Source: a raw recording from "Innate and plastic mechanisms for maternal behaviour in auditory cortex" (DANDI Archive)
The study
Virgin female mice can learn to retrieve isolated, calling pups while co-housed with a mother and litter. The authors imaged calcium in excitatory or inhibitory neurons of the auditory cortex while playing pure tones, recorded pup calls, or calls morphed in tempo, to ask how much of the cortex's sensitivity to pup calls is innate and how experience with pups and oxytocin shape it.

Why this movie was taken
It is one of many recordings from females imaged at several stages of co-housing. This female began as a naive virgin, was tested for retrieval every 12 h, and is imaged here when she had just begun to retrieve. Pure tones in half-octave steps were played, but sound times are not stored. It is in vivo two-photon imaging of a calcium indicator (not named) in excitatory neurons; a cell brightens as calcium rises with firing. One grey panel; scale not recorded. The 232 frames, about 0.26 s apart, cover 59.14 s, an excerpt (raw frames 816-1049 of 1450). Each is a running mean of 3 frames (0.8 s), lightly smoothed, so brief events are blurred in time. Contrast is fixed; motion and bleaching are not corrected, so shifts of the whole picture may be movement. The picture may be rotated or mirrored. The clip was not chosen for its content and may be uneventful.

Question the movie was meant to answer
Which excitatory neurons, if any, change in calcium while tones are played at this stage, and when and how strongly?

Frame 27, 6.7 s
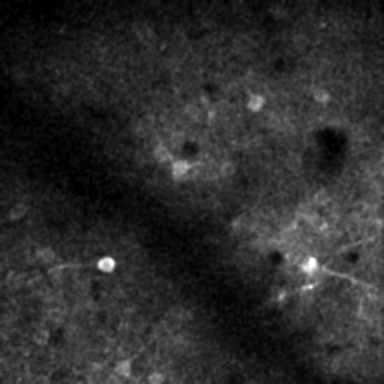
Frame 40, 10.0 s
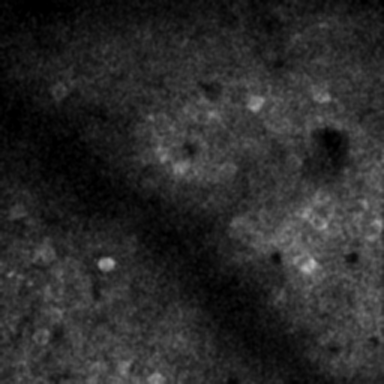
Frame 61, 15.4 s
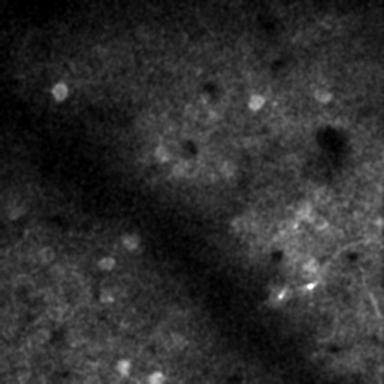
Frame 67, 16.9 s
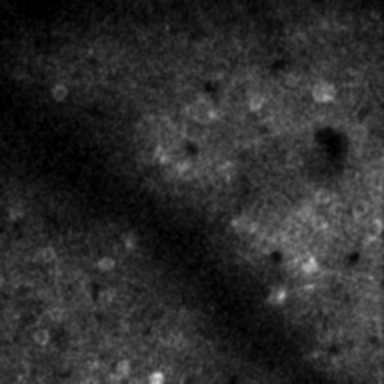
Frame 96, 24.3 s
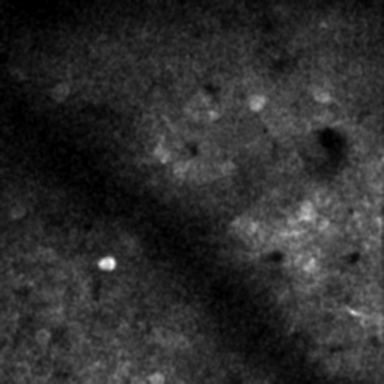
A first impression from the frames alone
One paired neurite lights up repeatedly, usually without a matching soma, and its path runs past the lower patch soma. The same two segments light near 6.7, 15.4-15.9, 27.6, 51.7 and 57.3-57.9 s. In most events the nearby soma changes little, and at 51.7 s they precede it and are dark at its peak. At 15.4 s the lit structure continues as a curving process that passes beside the lower patch soma toward the upper right. The upward branch that seemed to leave that soma at 6.7 s follows nearly the same path, so it may belong to this neurite rather than to the soma. Inference: this is a dendrite of a neuron outside the plane, or a dendrite with local calcium events and two hot spots (thick segments, branch points or in-plane dips). Dendritic spikes without somatic firing are known in cortex, but this movie cannot show them because the parent soma is not identified.

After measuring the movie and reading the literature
The "paired neurite" is probably a blurred neighbouring neuron
Two bright spots below a brain cell that flash together, mostly without a large flash of that cell, probably belong to a second, slightly out-of-focus neuron (its blurred cell body and a branch), and were seen in the same place, flashing together once, in a recording made before the mouse began to retrieve pups.

What cannot be settled comes first: without a z-stack nobody can say from this movie where the soma of the lit neurite is. The rest is counted evidence from one cell in one animal.

The observation holds. Two spots rise together in 5 of 5 claimed events, at nearly constant ratio (0.79-0.97), with negligible drift. They recur in the same field in the session 24 h before first retrieval, where they flash once. Over both movies, 4 of 6 segment events lack a large transient of the lower soma, and 4 of 6 large soma transients leave the segments within 0.10 of baseline. It is not perfect independence: at 6.7 s both fire, at 52 s the soma follows, and at 15.9 and 57.9 s the soma rises slightly. The correlation, 0.21, is not distinguishable from chance, but weak coupling is not excluded.

The reader's reassignment of the upward branch is supported. Fitted jointly, it follows the segments and not the lower soma in the main movie (t=14.6, largest shifted value 5.6), more weakly in the other (4.5 against 3.4). The link between the two spots is clear in the main movie (9.6 against 3.0) but fails in the other (3.2 against 3.9).

My reading of the structure differs. The left spot is a core on a round halo. At a quarter of its peak it is 15-17 px across in 6 of 6 events, like the lower soma (16-18 px), while the right segment is 9-13 px in 5 of 6. It also decays more slowly than the right segment in 5 of 5 measured events, as somata do relative to dendrites. The simplest account is a neighbouring neuron slightly out of plane, with a proximal dendrite near the plane: about 75%. Against it, the core at half-peak is narrower than a soma, the halo alone is clearly slower in only 2 of 4 events, no ring is visible, and vessel scatter could widen the spot. A dendrite of a more distant neuron remains at about 18%.

Local dendritic spikes are untested, not disproved. The right segment leads by 0.04-0.15 s at half-rise in 6 of 6 events on unclipped pixels, but less or not at all in two when all pixels are used, and 0.8 s averaging prevents any causal use. Isolated tuft events were 1.4% in layer 5 neurons with known somata; in auditory cortex layer 2/3, single-branch events are already described as occasional.

The source paper could not be opened. Out-of-plane cells mixing into regions of interest is a known issue. What remains is practical: a region drawn generously around this soma would mix in signal from another source.

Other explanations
1. Dendrite of a neuron whose soma lies farther away, with two hot spots (first reader's main reading): about 18%. For: narrow core, no ring, failed link in the other movie. Against: soma-sized halo and slower left-spot decay.
2. Local dendritic calcium events without firing (overlaps rival 1): about 5%. Untestable here. For: on unclipped pixels the right segment leads the left at half-rise in 6 of 6 events, by 0.15-0.59 frame (0.04-0.15 s). Against: with all pixels the lead vanishes in 2 of 5 timed events (27.6 and 52 s), the halo leads at 52 s (weak signal), and dendrites are reported to have faster kinetics than somata. The second blurred spot also shows its process first (0.3-0.4 frame, one event), though the lower soma leads its own dendrite in the 3 matched events (its trace clips in one in the main movie).
3. Lower soma's own dendrites: about 2%. For: 2 of 6 segment events lie beside a large soma transient and 2 more beside a small one. Against: 4 of 6 large soma transients leave the segments near baseline.
4. Motion, focus, vessel or display artefact: under 1%.

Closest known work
Nearest: PMC6974354 (opened, passages): layer 5 neurons of mouse V1, soma, trunk and tuft imaged semi-simultaneously. Same: compartments tightly coupled, rise and decay slower in soma than dendrite; 1.4% of tuft events lacked a somatic event. Differs: layer 5, known parent soma.
PMC9233502 (opened, passages): tuft and basal dendrites of layer 2/3 neurons in mouse auditory cortex, tuft traced to soma with z-stacks; branches usually share activity, with occasional single-branch events. Differs: anaesthetised, fear learning.
PMC5823956 (opened, passages): FISSA; signals from other cells' neurites and somata above and below the plane mix into a region of interest. Differs: a tool.
PMC8387235 (opened, passages): related co-housing study; passages show photometry and units, not dendrites.
PMC10192216: seen as abstract only.
Left as new: nothing general; only the assignment of one branch in one field.

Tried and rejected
Ownership by the lower soma: disfavoured, not excluded. Drift and background brightening: rejected. Fully independent segments: rejected for the 6 large events; tiny rises may be unpaired. My first halo size (fixed brightness threshold) was misreported and depended on event brightness: the true extents were 19-36 x 21-35 px; replaced by peak-normalised sizes. Not runnable: z-stack or depth; raw unaveraged frames and the rest of the 1450 frames; tone-locking, since sound times are not stored.
Data processing: averaging and excerpting cannot create two fixed spots or a branch, nor the pattern of soma events without segments. The 3-frame mean blurs onsets, so sub-frame lags cannot show order of cause, and may merge short events. Smoothing and 1.5x enlargement widen all structures alike. Clipping affects up to 19 right-segment pixels in the largest events and flattens the soma near 52-54 s. The excerpt limits counts to 5 events, plus 1 in the other movie.

